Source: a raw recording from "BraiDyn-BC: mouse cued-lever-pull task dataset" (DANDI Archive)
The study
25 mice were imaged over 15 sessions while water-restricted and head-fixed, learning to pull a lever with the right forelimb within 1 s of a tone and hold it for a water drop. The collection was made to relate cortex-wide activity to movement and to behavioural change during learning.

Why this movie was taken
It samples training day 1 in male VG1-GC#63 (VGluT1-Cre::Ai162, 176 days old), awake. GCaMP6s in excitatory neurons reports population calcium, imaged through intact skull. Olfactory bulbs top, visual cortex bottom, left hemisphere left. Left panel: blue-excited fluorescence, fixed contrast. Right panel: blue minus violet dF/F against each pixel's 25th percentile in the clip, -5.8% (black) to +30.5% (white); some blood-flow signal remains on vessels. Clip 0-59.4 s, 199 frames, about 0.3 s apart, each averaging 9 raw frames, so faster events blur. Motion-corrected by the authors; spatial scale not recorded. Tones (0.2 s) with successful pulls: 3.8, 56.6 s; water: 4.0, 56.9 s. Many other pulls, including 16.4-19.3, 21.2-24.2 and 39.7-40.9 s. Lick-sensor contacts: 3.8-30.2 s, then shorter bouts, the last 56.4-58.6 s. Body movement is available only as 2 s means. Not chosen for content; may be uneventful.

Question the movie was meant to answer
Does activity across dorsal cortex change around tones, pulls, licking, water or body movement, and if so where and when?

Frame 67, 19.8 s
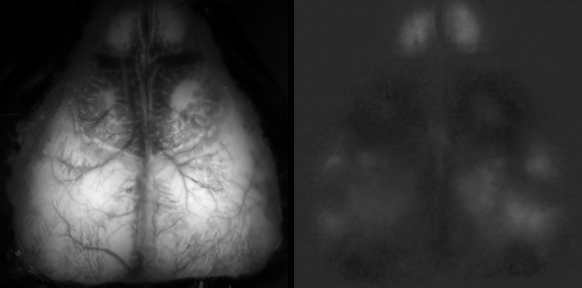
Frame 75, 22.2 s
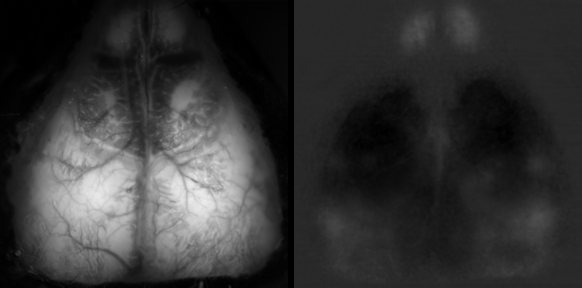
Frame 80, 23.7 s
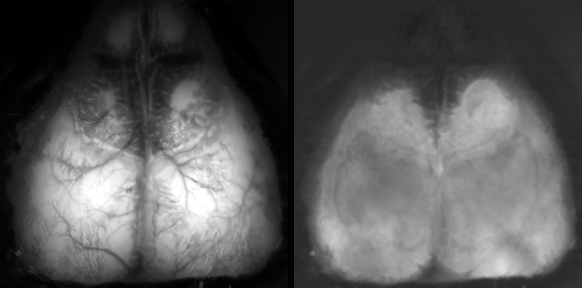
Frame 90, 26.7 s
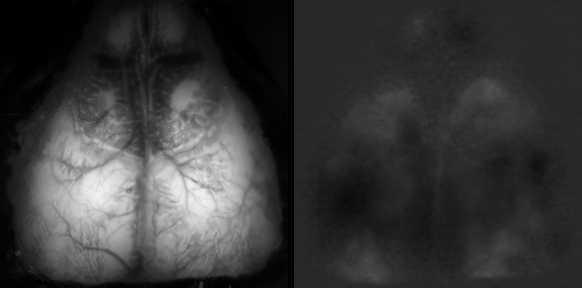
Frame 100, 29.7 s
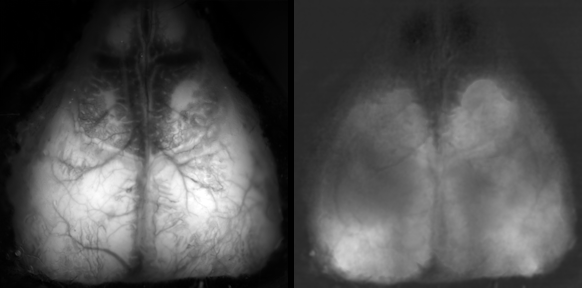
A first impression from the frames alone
A one-sided right lateral focus is often already active just before bilateral surges. Seen: a discrete right lateral focus with a weaker or absent left partner stands out at 18.6, 33.9-34.2, 39.3, 47.1 and 55.2-55.8 s, and my notes add 43.8 s. Each is followed by a cortex-wide surge (18.9, 34.5, 39.6, 44.1, 47.7, 56.1 s). The notes treated these one by one as local whisker or face activity. A fixed site that repeatedly leads surges suggests an initiating zone. Inference: it could be a benign lead-in (left whisking, face or posture before a pull) or the fixed onset zone expected of abnormal synchronous discharge, so it bears on the main ambiguity of the clip. Not obligatory: the site was dim at 27.0 s before the 27.6 s surge, and a small right focus at 17.4 s did not lead straight to one.

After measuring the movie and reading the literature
Right-side spot is real, not an initiating zone
A spot on the right side of one mouse's cortex lit up before 5 of 15 brain-wide bursts on one training day, but the other 10 began without it and the pattern did not hold firmly on later days, so normal one-sided face or whisker activity around lever pulling is likelier than a place where bursts start.

The first reader saw a patch on the right of the cortex light up shortly before several cortex-wide surges and asked whether it could be an initiating zone. The tests that would settle this, full-rate latency, whisker video, atlas registration and field potentials, could not be run here.

The patch is real and stays in nearly the same place. It is present in uncorrected fluorescence, so the blood-flow correction did not make it. The excerpt's averaging matters, however: two of the listed examples, 18.6 and 43.8 s, are already the first rising frames of surges, and a partly begun surge in which the right side responds more would look like a focus.

One result goes against my reading. When the patch appears while cortex is otherwise quiet, a surge followed within 1.2 s in 5 of 5 episodes, more than in time-shifted data (p<0.006). The place was chosen on this clip, and at the same threshold the effect did not repeat in the same mouse: 2 of 5 on day 3 and 1 of 6 on day 9. A stricter threshold gave 2 of 2 on day 3 (p=0.048) and 1 of 3 on day 9.

The reverse claim fails. Only 5 of 15 surges were preceded by the patch. Mean right-left difference before surges is not raised (p=0.23), no place leads in the map-wide test (p=0.97), and the patch is the most advanced of 11 sites in 2 of 14 surges. Right precedes left by a median 0.013 s, too little to measure at 0.3 s sampling. An initiating zone is therefore not supported.

In the main clip the right site rises more than its mirror in 12 of 15 surges (p=0.004); this is weaker on day 3 (7 of 11) and day 9 (7 of 12). Other mice show no right lead.

Surges accompany pulls in 12 of 15, 10 of 11 and 11 of 12 cases on the three days, and the right-left difference peaks in the frame of pull onset on all three. The patch co-varies with a frontal spot, clearly in main and weakly later. I infer one-sided whisker, face or posture activity around pulling, about 75% likely. Cause is untested, and the three surges without a nearby pull look no different.

The source reports pull-aligned cortical activity, lateralised whisker responses and no aberrant events. The nearest opened paper, PMC9671502, finds widespread activity before self-initiated pulls. What is left is a small observation in one mouse on one day.

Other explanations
(1) Fixed onset zone of abnormal synchronous discharge, about 4%. For: 5 of 5 right episodes in main led to a surge. Against: 10 of 15 surges had none; not repeated at the same threshold on day 3 (2 of 5) or day 9 (1 of 6); no fixed first site; surges track pulls; authors report no aberrant short, large events in their animals (their statement). No field potential available.
(2) One-sided preparatory signal ahead of a pull, distinct from whisker or face movement, about 10%. For: 5 of 5 episodes; R-L marginally raised 0.3 s before pulls on days 1 and 3. Against: at 0.9 and 0.6 s before pulls R-L is not raised on any day; AUC for a coming surge 0.63, 0.58, 0.53, none significant; an olfactory-bulb dip predicts better on days 3 and 9 (AUC 0.21, 0.10) but not significantly in main (0.36, p=0.12).
(3) Optical or expression asymmetry scaling a bilateral response, about 8% alone. For: right rises more in 12 of 15 surges. Against: R-L falls to -5.8 in the same clip.
(4) Blood-flow subtraction, motion or frame averaging, about 3% for the focus itself. Focus is in raw blue fluorescence. But averaging 9 frames can make a partly begun surge look like a separate focus, likely at 18.6 and 43.8 s.
Picking by eye accounts for part of the word 'often'.

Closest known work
Nearest paper opened: PMC9671502 (passages). Same: wide-field imaging of mice making self-initiated right-paw lever pulls; cortical activity before pulls, decodable from many areas including bilateral barrel cortex. Differs: no one-sided right barrel lead in the passages read. Left as new: only that one mouse showed a right lateral focus before 5 of 15 surges on one day.
PMC12307678 (opened): same dataset; pull-aligned maps and lateralised whisker responses; not this focus.
PMC5604087 (opened in passages): GCaMP6 epileptiform events brief, large, anterolateral, nearly always bilaterally symmetric, absent in Slc17a7-Cre;Ai95 (0/7); Ai162 not seen in the passages read.
PMC10860602 (opened in passages): whisking changes barrel-cortex firing; no wide-field laterality.
PMC7332290 (opened in passages): movement and licking activate barrel and midline areas in wide-field GCaMP6; signals averaged across hemispheres in its model.
PMC8253780 (abstract only): left-right barrel correlation falls during whisking; compatible with one-sided activity, electrophysiology.
PMC6510533 (abstract only): ongoing wide-field activity largely bilateral.
PMC6891063: known only by title from the source references, 'Whisking asymmetry signals motor preparation and the behavioral state of mice'; not available, so not tested.

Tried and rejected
Repeated frames, saturation and blood-subtraction as the source of the focus: rejected. Map-wide pre-surge search: null on days 1, 3, 9 (script stopped at the fourth movie, other mice redone with scaled thresholds). It is sensitive to a large effect (it detected an onset asymmetry in main) but that peak was medial frontal, so it is not a positive control for this site; the episode test did detect the main-clip effect. Latency at 0.3 s: no usable lead, cannot exclude shorter ones. Olfactory-bulb dip found on days 3 and 9; its cause (sniffing or breathing) untested. Surge counts differ by detector: 14 or 15. Midline was approximate (149.5 or 146.5). Many tests were run without correction.

